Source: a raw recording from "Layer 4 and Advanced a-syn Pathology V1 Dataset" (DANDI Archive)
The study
Alpha-synuclein preformed fibrils, which seed Lewy-like aggregates, were injected into mouse primary visual cortex (V1), and neuronal calcium was imaged there in vivo: layer 4 at 3-6 months after injection, and another mouse line at a more advanced stage.

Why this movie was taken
It is one of many recordings collected to follow V1 activity; nobody chose it for what it shows. It is a spontaneous activity run in a live Scnn1a-Cre:GCaMP8s mouse, 4 months after injection; the file does not say whether this mouse got fibrils or was a control. GCaMP8s, targeted mainly to layer 4 excitatory neurons, brightens when they fire; it does not label aggregates. Two-photon, one plane, depth not given. Left: fluorescence, fixed contrast. Right: dF/F of the same field against each pixel's 30th percentile in this clip, 0% black to +98% white; fine speckle is noise, embossed edges are motion. 150 frames, 0-59.6 s, each averaging 4 raw frames taken at 10 Hz (about 0.4 s per frame), so brief events are blurred. The clip is raw frames 1477-2076 of 3000, rigidly aligned and smoothed; bleaching uncorrected. Scale not recorded; the view may be rotated or mirrored.

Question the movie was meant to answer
What spontaneous calcium activity, if any, occurs in this field, in which cells, when, and how far is it shared between cells?

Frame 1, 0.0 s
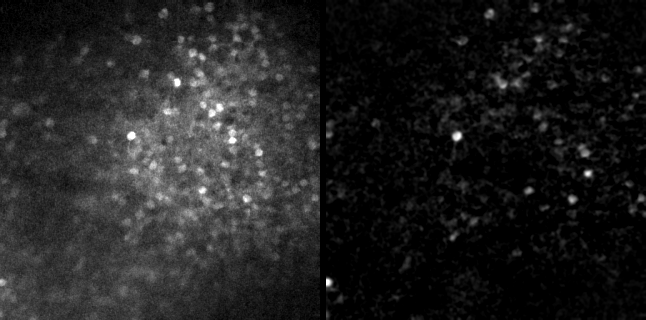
The labelled cells are mostly layer 4 excitatory neurons of V1, the main cortical recipients of visual thalamic input, which they pass on to each other and to layer 2/3. When such a neuron spikes, calcium enters through voltage-gated channels and GCaMP8s brightens, then dims as calcium is cleared, so each soma reports its own recent firing. With no stimulus programmed, activity should come from ongoing thalamic and recurrent cortical drive, shaped by the animal's arousal. The run asks which cells fire this way and whether they fire together; alpha-synuclein aggregates could disturb that balance, but they are unlabelled and this mouse's treatment is unknown.

At the start, the network is sparsely active. Many somata, some ring-shaped because the indicator is largely excluded from the nucleus, sit in a hazy patch of neuropil, yet only a scattered minority are clearly above their own baseline. The strongest is a neuron on the patch's flank, with a faint strand below it that may be its dendrite; another lies at the field's edge, and several weaker ones are dispersed among silent neighbours. Some bright somata barely register in dF/F, so their brightness probably reflects high expression or steadily raised calcium. One frame cannot show whether the active cells began firing together.

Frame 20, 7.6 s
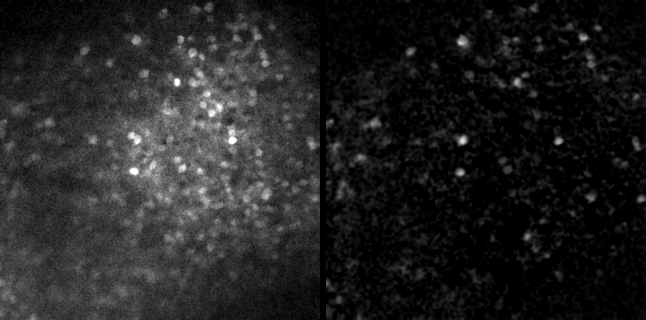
Activity passes among small subsets of layer 4 neurons instead of sweeping the whole population. The flank neuron that led at the start falls back within about 2 s as its calcium is cleared; an adjacent soma then flares at 2.8 s and more strongly at 7.2 s, so a different cell has fired, twice. Another neuron on the patch's far side stays raised to about 4 s before fading, longer than one brief burst should last, so it probably fired repeatedly.

The clearest overlap comes near 4 s, when about five somata in one part of the patch, including two close pairs, are bright together while most neighbours stay quiet. They come on one after another between 2.4 and 4.0 s and part just as unevenly: most decay within about 2 s, but one stays high to about 7 s. Common thalamic input or local recurrent excitation could recruit such a group, but so could chance overlap, and signal can bleed between touching cells.

By 5.2 s a central neuron has joined the one that stays high. It was bright at rest but only weakly above baseline at 0 s, so high resting brightness did not mean it was silent or saturated.

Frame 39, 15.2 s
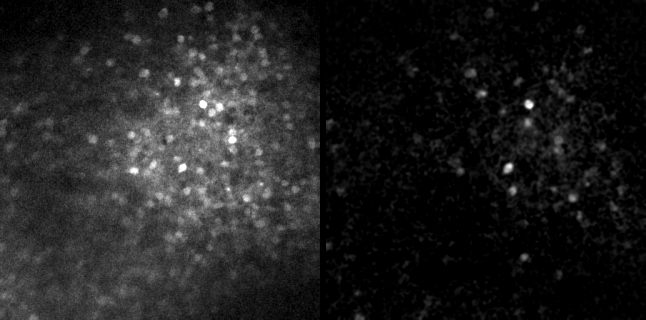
Activity keeps changing hands, but gradually: about half the somata raised at one moment are still raised about a second later, and the set turns over across several seconds. Most neurons raised at 7.6 s are back near baseline by 10 s, when two somata at the patch's upper margin dominate; one stays high to about 12 s. An elongated source in the sparsely labelled tissue also rises, perhaps a tilted soma or a dendrite, and fades to a streak by 11.2 s.

A neuron on the patch's lower flank switches on between 11.2 and 12.0 s, stays near the display ceiling to 13.6 s and has fallen to under half by 15.2 s. A plateau of about 1.6 s needs continued calcium entry, so it probably kept spiking before clearance and sensor off-rate produced the tail. A near neighbour joins only at 13.6–14 s, so the two are at most loosely coupled.

At 14.8 s two separated neurons in the patch centre come on within the same averaged frame and are bright together at 15.2 s, with weaker cells and faint haze in the neuropil between them. Shared input could cause this, as could chance overlap, and most neighbours stay quiet. No population-wide event is visible.

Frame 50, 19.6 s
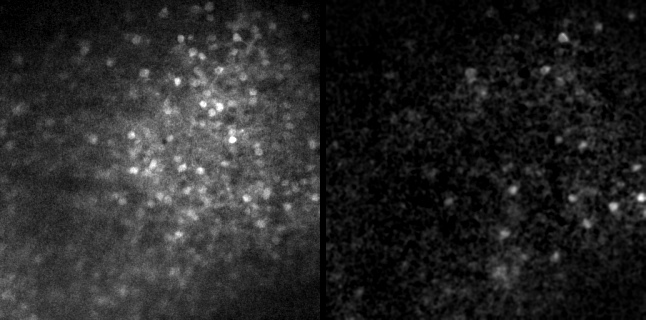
Firing shifts into a local group on one flank of the patch, with staggered rather than simultaneous recruitment. The central pair from 15.2 s fades as the central neuron last strong at 5.2 s fires again, peaks at 16.0 s and decays over about 2 s. Two flank neurons rise by 16.8 s and a third joins by 17.6 s. That third cell is the lower-flank neuron whose long burst began near 12 s; it had faded almost to baseline by 16.8 s, so it has probably fired again. One of the first two dims at 17.6 s and rebrightens at 18.0 s, which clearance alone cannot explain; it probably spiked again.

By 18.8 s two of the trio have dimmed under faint local haze, perhaps calcium in dendrites and axons or in out-of-focus cells. Neurons at the adjacent field edge are now active, and at 19.6 s one there and a nearby soma dominate. Shared drive or recurrent excitation could link them, but this is too irregular to call a travelling wave. A diffuse rise below the patch has no clear soma. Most neurons stay near baseline.

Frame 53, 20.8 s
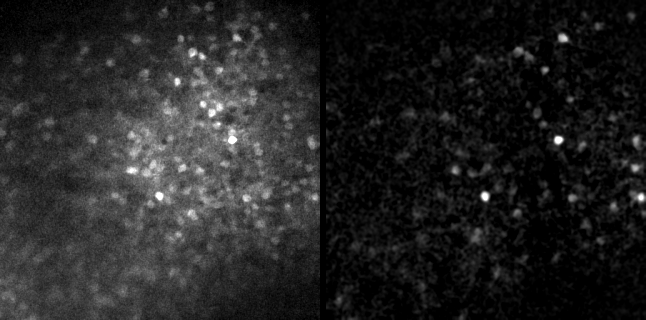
Two separated layer 4 neurons take over as the strongest sources, while activity at the field edge continues. One, on the patch's lower flank, is at baseline at 19.6 s, begins to rise at 20.0 s and is strong by 20.4 s. The other, more central and already bright at rest, climbs from a faint signal to its highest level at 20.8 s. GCaMP8s is known to respond to a spike within a fraction of one averaged frame, so these stepwise rises probably reflect several spikes adding calcium faster than it is cleared.

Near the upper margin, one soma peaks around 20.0–20.4 s and stays raised, while a neighbour peaks at 20.0 s and fades. A close pair beside them rises only modestly. Meanwhile the diffuse signal below the patch and two somata above it weaken. The overlapping but differently timed responses suggest loosely shared drive at most; chance overlap remains possible, and most neurons stay near baseline.

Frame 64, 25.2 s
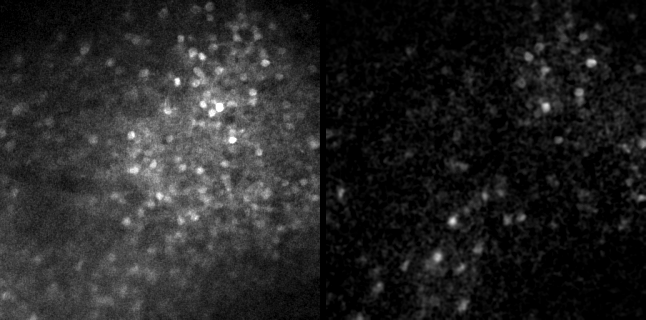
Layer 4 firing passes from a few strong, isolated neurons to two looser groups. The bright central neuron stays high from 20.8 to 23.2 s, then falls to about half its peak by 24.4 s, so it probably kept spiking for over 2 s before clearance won. Its lower-flank counterpart follows another course, fading by 22.4 s and rising again at 23.6 s, which suggests a second burst and argues against tight coupling. A soma below that neuron is bright by 22.4 s and decays over about 2 s. At the field edge the leading cells weaken, but another there flares at 22.4–23.2 s and is raised again by 25.2 s, so that region has not fallen silent.

From 23.6 s several upper-patch neurons rise, most of them faintly, with haze between them at 24.4 s; by 25.2 s three somata stand out. Small axial motion could add to the faintest rises. Below the patch, compact sources, probably somata, now emerge from diffuse signal; one is already raised at 22.4 s. Local recurrent excitation or shared thalamic drive might recruit each group, but the centre between them stays mostly quiet.

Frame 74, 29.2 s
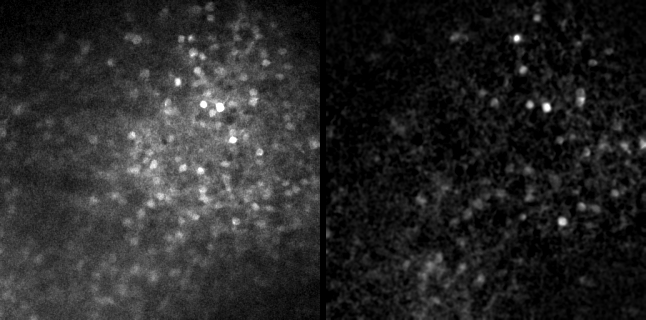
Layer 4 firing contracts from the two loose groups into a handful of strong neurons, mostly in the upper patch. The somata below the patch outlast the first upper group: all are bright to about 26.4 s, most then fade over roughly 2 s, and one holds to about 28.8 s, leaving mainly diffuse signal by 29.2 s.

In the upper patch, one neuron rises at 26.4 s, peaks near 27.2 s, dims and partly recovers at 28.8 s, so it probably fired more than once. Just below it, a closely spaced pair brightens within the same averaged frame at 27.6 s. One was near baseline at 25.2 s; the other was raised then and had faded, so it probably fired again. By 29.2 s the first has dimmed while the second, after a dip, strengthens, which shows they can fire separately and argues against simple signal bleed. At the upper margin, one soma is raised at 28.4 s, then its neighbour dominates at 28.8–29.2 s.

A field-edge neuron flares at 28.0–28.4 s, and a distant lower-flank neuron stays raised from 27.6 to 29.2 s, overlapping the pair. Shared drive or recurrent excitation may link the upper cells, but chance overlap would also fit.

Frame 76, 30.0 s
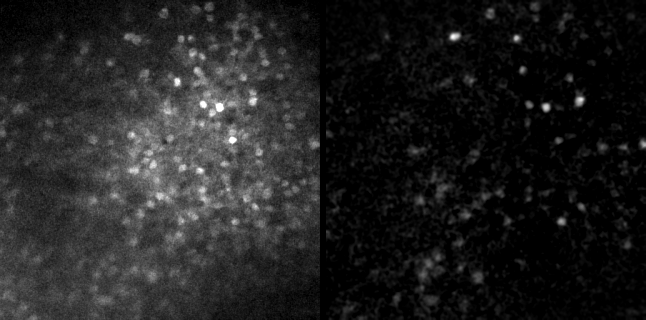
Layer 4 activity passes to new neurons while those that led at 29.2 s mostly decline. At the patch's sparsely labelled upper flank, an elongated source, perhaps two touching somata, is faint at 29.2 s, clearly raised by 29.6 s and among the strongest by 30.0 s, probably as successive spikes add calcium. On the opposite flank, one soma of a closely stacked pair strengthens by 29.6 s and stays high as the cell above it fades, so the two are not simply rising together. A weaker neuron nearby also emerges at 29.6 s.

The upper-margin neuron, both cells of the central upper pair and the distant lower-flank neuron dim gradually over the same 0.8 s. Their parallel decline need not mean coupling, since calcium clearance after separate bursts would look alike. The faint background across much of the patch also falls, perhaps from less neuropil activity, though a slight focus shift could contribute. The diffuse signal below the patch persists.

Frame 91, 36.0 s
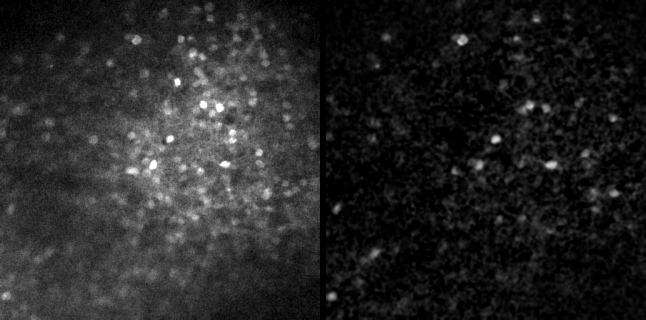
Layer 4 firing keeps rotating through small sets of neurons, some of which fire persistently or repeatedly. On one flank, a neuron near baseline at 30.0 s is strong by 31.2 s, stays high through 32.8 s, falls to about half by 34.0 s and lingers there to 36.0 s, so it probably spiked for over a second and then more weakly. The elongated upper-flank source now looks like two touching somata: the one active at 30.0 s fades by 31.2–32.0 s, while its neighbour peaks at 32.0 s, returns near baseline by 33.6–34.0 s, flares at 34.4–34.8 s, dips at 35.6 s and rises again at 36.0 s, which suggests repeated bursts.

The signal below the patch fades by 34.0 s, when two separated neurons at the opposite field edge are raised. Both stay raised to 36.0 s, which fits shared drive or coincident bursts. One central upper neuron rebrightens at 34.0 s. A neuron beside a dark, possibly vascular profile fires strongly by 35.2 s, a flank neuron near it joins by 35.6 s, and two more central cells stand out at 36.0 s. Most neighbours stay quiet, with no population-wide event visible.

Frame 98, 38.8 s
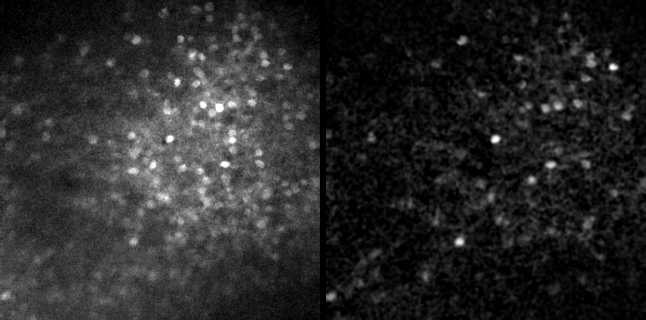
Layer 4 firing now combines a few long-lasting bursts with a new group recruited in the upper patch. The neuron beside the dark profile, already strong at 35.2 s, stays high through 38.8 s, so it probably keeps spiking. A central neuron raised at 36.0 s is strongest from 36.4 to 37.2 s and then declines over about 2 s, as clearance outpaces new calcium entry. The upper-flank source brightens again at 36.4 s and stays high to 38.0 s before dimming.

From 37.6 s, several upper-patch somata rise modestly amid faint neuropil haze, while a neuron at the patch's outer flank climbs from faint to strong by 38.4 s. This overlap fits a shared local input, though slight motion or focus change may add to the haze. A distant neuron below the patch builds more slowly, from near baseline at 36.0 s through a plateau around 37.2–37.6 s to strong at 38.8 s. Of the two opposite field-edge cells, one fades while the other stays weakly raised, which argues against tight coupling.

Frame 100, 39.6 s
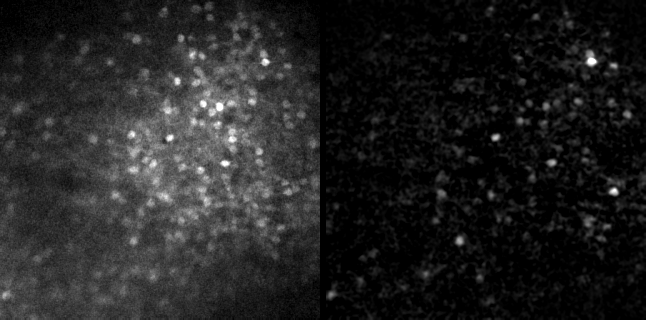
Layer 4 firing passes from the upper-patch group to two widely separated neurons, while most earlier leaders decline. One, beside the outer-flank neuron that led at 38.8 s, climbs from a weak signal to strong by 39.2 s and is the brightest source by 39.6 s; a soma just above it is also raised, though signal may bleed between the two. The other, much lower on the same flank, is faint at 38.8 s and strong by 39.6 s. Their matching rises fit a shared input, but cells between them stay mostly quiet, so chance overlap is equally plausible.

The outer-flank neuron fades as its neighbour rises, so the two are not firing in step. The row of upper-patch somata and the background haze also fall, one soma in the row faster than the others, which suggests the group's drive has ended, although a focus shift may contribute to the haze. The neuron beside the dark profile finally dims after its long burst, as clearance probably begins to exceed calcium entry.

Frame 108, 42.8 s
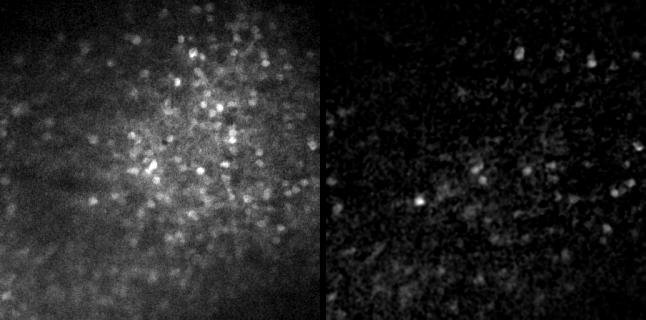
Layer 4 activity thins modestly, then a local lower-patch group joins. The neuron that dominated at 39.6 s stays strong to about 41.6 s before weakening, so it probably kept spiking. A lower-flank neuron joins by 40.0 s and then declines, while an isolated upper-margin neuron rises by 40.8 s, stays bright through 41.6 s and is nearly back to baseline by 42.4 s. At 41.6 s about seven somata still stand out from their surroundings, more than at some earlier moments, so the cells are not silent. The background, however, is at its lowest: it drops about 10% over the upper patch and nearby sparse tissue but only 2–8% lower down. That unevenness fits reduced neuropil activity better than uniform dimming, though a focus shift could contribute.

A flank neuron, faint at 41.6 s, rises by 42.0 s and is the strongest by 42.8 s; a close pair and a more central neuron follow by 42.4 s. Haze between them suggests active neurites or out-of-focus cells. This local onset would fit shared thalamic or recurrent drive, but so few cells could overlap by chance, and most neighbours stay quiet. Separate upper-patch and field-edge cells are also raised, so the activity is not confined to this group.

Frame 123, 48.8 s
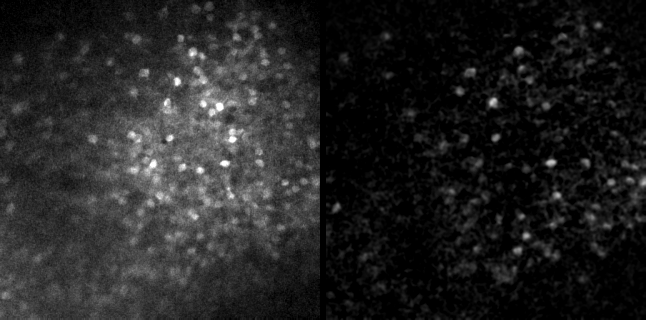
The lower-patch group breaks up instead of spreading, and layer 4 firing passes to a few central neurons with long calcium responses. The flank neuron decays from 42.8 s and is weak by 44.8 s, while a central neuron only modestly raised at 42.8 s becomes the strongest source at 44.0 s and then declines over about 4 s. A soma below the group brightens at 43.6–44.0 s but is largely back down by 45.2 s.

Two other separated neurons are both strong by 44.8 s. One fades clearly by 46.8 s. The other, the neuron beside the dark profile and faintly raised at 44.0 s, dims to 46.4 s and rebrightens at 47.2–47.6 s, so it probably fires a second burst; it is still visible at 48.8 s. Shared input could trigger both, but their later courses differ.

Compact sources and diffuse signal below the patch also rise by 44.0 s, so the activity reaches beyond the centre; at 44.8 s about twice the usual number of somata are raised. An upper neuron leads at 48.0 s. By 48.8 s, another upper-patch soma stands out, as does the central neuron that had been strong around 37 s, while most other neurons remain quiet.

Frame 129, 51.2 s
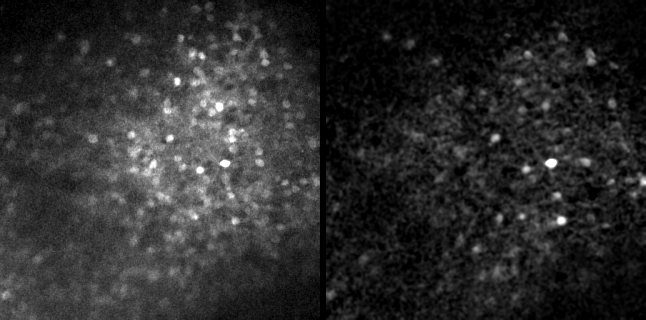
Layer 4 firing concentrates in one central neuron that keeps adding calcium while its neighbours fire briefly and in turn. That neuron, already raised at 48.8 s, holds steady to 49.6 s, steps up at 50.0 s and stays near the display ceiling from 50.4 through 51.2 s, so it probably shifts from modest to faster spiking. A cell above it builds from 49.2 s, peaks at 50.0 s and fades. A close neighbour is faint at 50.0 s, strong at 50.4 s and already dimming by 50.8 s. A lower neuron then jumps from near baseline to strong between 50.4 and 50.8 s.

This sequence fits loosely shared drive, but the staggered peaks argue against one synchronous input. A field-edge cell also rebrightens by 50.4–50.8 s, so the activity is not confined to the centre.

At 51.2 s a faint rise spreads across the field. It is strongest over the labelled patch, at roughly 9–14%, and only 0–3% in the upper sparsely labelled corner, so neuropil activity explains it better than a uniform brightness change; a focus shift is not excluded. Most somata do not join it.

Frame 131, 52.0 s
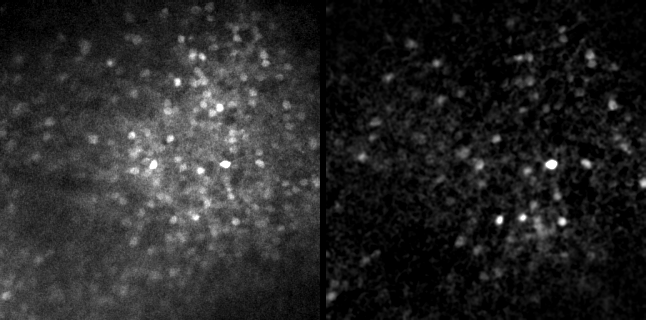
Layer 4 firing extends into a loose row of lower-patch neurons, recruited one after another, while the dominant central neuron stays at the display ceiling and so probably keeps spiking. The lower neuron that jumped up by 50.8 s holds to 51.6 s, then loses about a quarter of its signal by 52.0 s. A second cell in the row goes from weak to strong by 51.6 s, and a third, between them and already moderately raised, steps up at 52.0 s. Haze appears beside them at 51.6 s and persists, probably from active neurites or out-of-focus cells. Their overlap fits shared local drive, but the steps of about 0.4 s or more argue against one synchronous input. A neuron beside the central one also strengthens, while another central cell fades by 52.0 s.

The field-wide rise mostly subsides by 52.0 s, while many weak somata stay raised together, even in sparsely labelled tissue. A broad, weak rise in firing could produce this, and so could a small focus shift that brings other cells into the plane; these frames do not separate the two, so the faintest rises remain doubtful as firing.

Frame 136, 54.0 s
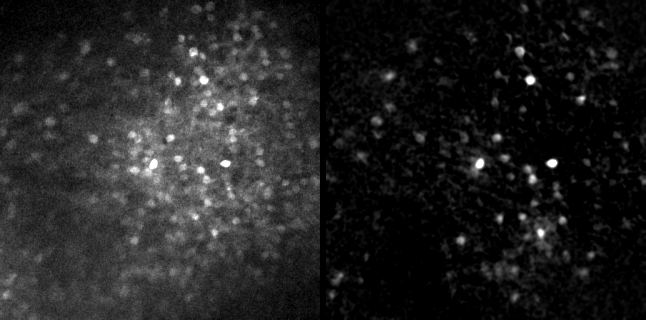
The layer 4 population reaches its broadest activity so far as the lower-patch row winds down and new neurons take over around it. About 22 somata are raised at 52.8–53.2 s, more than twice the usual nine and slightly more than independent timing would give, though slight motion could add to the faintest.

The row's three cells dim gradually from 52.0 to 54.0 s, as clearance probably outpaces new calcium entry. A neuron just below them rises at 52.4 s, is strongest near 52.8–53.2 s and has mostly faded by 54.0 s. Within the haze beside the row, a soma sharpens at 53.6 s and is strong by 54.0 s; the haze came well before it, so it probably includes other cells' neurites or out-of-focus somata.

A flank neuron, bright at rest, climbs steadily from 52.0 s and stays high from 52.8 s, probably through sustained spiking. A central neuron peaks around 52.8–53.2 s, then dims. The dominant central cell stays near the display ceiling, so smaller changes in its firing could be hidden. Two upper-patch neurons join at 53.2 and 53.6 s, the second strong by 54.0 s.

The overlap fits weakly shared drive, but entry is staggered and most neurons stay out, so this is not a population-wide event.

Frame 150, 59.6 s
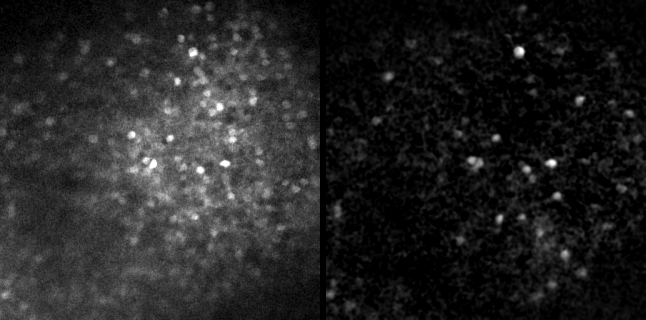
Layer 4 activity falls back from its broad peak to an ordinary level, then picks up in a different mix of cells. The upper-patch neuron that was strongest at 54.0 s has lost about half its signal by 56.0 s, and the neuron beside the dark profile flares again by 54.4 s, its third burst, then declines slowly. The dominant central cell and the bright flank neuron also dim. At 57.2–57.6 s six to eight somata still stand out, including a close central pair, so the network is not silent. Clearance after overlapping bursts explains most of the fall; the background also darkens, mainly over the patch, which fits less neuropil activity, though a focus shift could contribute.

By 58.8 s a soma touching the flank neuron outshines it, so they can fire separately. By 59.2 s the central cell rebrightens, and by 59.6 s an upper neuron that had faded by 54.8 s is strong again, probably from new spikes. Lower-patch somata and haze also return.

Over the minute, spontaneous firing is sparse, rotating and often repeated in the same cells, with loose, mostly chance-level overlap, one broader moment near 53 s and no population-wide event. It cannot reveal this mouse's treatment.

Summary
Layer 4 excitatory neurons receive thalamic input to V1 and excite one another; spiking admits calcium, brightening GCaMP8s until clearance dims it. With no stimulus programmed, a scattered minority of neurons is raised at 0 s, usually about nine at a time, and the set turns over across several seconds. About five somata are bright together near 4 s after staggered onsets. A lower-flank neuron plateaus at 12.0–13.6 s, staggered flank activity follows at 15–20 s, then two separated neurons dominate at 20.8 s. Loose groups above and below the patch appear around 25 s and shrink to a few strong cells by 29 s. From 31 to 39 s some neurons stay high for seconds, including one beside a dark, possibly vascular profile that fires again at 44.8–47.6 s and 54.4–56.4 s. A lower-patch group rises by 42.8 s, then breaks up. A central neuron steps up at 50.0 s and stays near the display ceiling to about 55 s while a lower row joins in turn. Activity is broadest at 52.8–53.2 s, with about 22 somata raised, is back to an ordinary level by 57.6 s, and picks up in a different mix by 59.6 s.

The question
The movie answers partly. It clearly shows sparse, continual spontaneous activity in scattered somata, several of them active repeatedly: one central neuron is raised at 36.0, 48.8 and 59.6 s. Sharing is weak. Pairwise correlations average close to zero, with only a small excess among cells in the nearer part of the field, and onsets are no more synchronous than in time-shifted traces, so the overlaps near 4 s, 20 s, 25 s and 42–44 s could be chance. Only the overlap at 52.8–53.2 s slightly exceeds chance, and a small focus shift could add to it. No population-wide event is visible. The field-wide rise at 51.2 s is strongest over the patch, which suits neuropil activity better than uniform brightening, but focus is not excluded. About 0.4 s averaging, one plane, neuropil haze and a one-minute clip leave spike timing and fine firing order unresolved. Layer 4 identity rests on the labelling, and neither treatment nor any effect of alpha-synuclein can be inferred.

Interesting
First, some neurons stay raised for seconds, such as the one beside the dark profile (35.2–38.8 s) and the central cell (50.0–55 s). This probably reflects sustained spiking, though slow calcium clearance could contribute and the display ceiling hides the top of the response; I am moderately confident. Targeted cell-attached recording during imaging would separate them.

Second, the background falls at 41.6 s and 57.2–57.6 s and rises at 51.2 s, unevenly across the field, while the number of active somata at the low points stays near normal. Neuropil activity, perhaps gated by arousal or thalamic drive, might swing separately from local somata, but three examples make this tentative and focus shifts may mimic it. Correlations across all 3000 raw frames, tested against time-shifted data and alongside pupil, running and axial-motion measures, would help.

Third, a few somata stay bright with little dF/F in many frames. High expression, steadily raised calcium or tonic firing could explain this; the percentile baseline would hide steady activity. The brightness is clear, its cause is not. Calcium-insensitive excitation, a co-expressed red reference and post-mortem phospho-synuclein staining matched to the same cells could distinguish expression, calcium load and pathology.

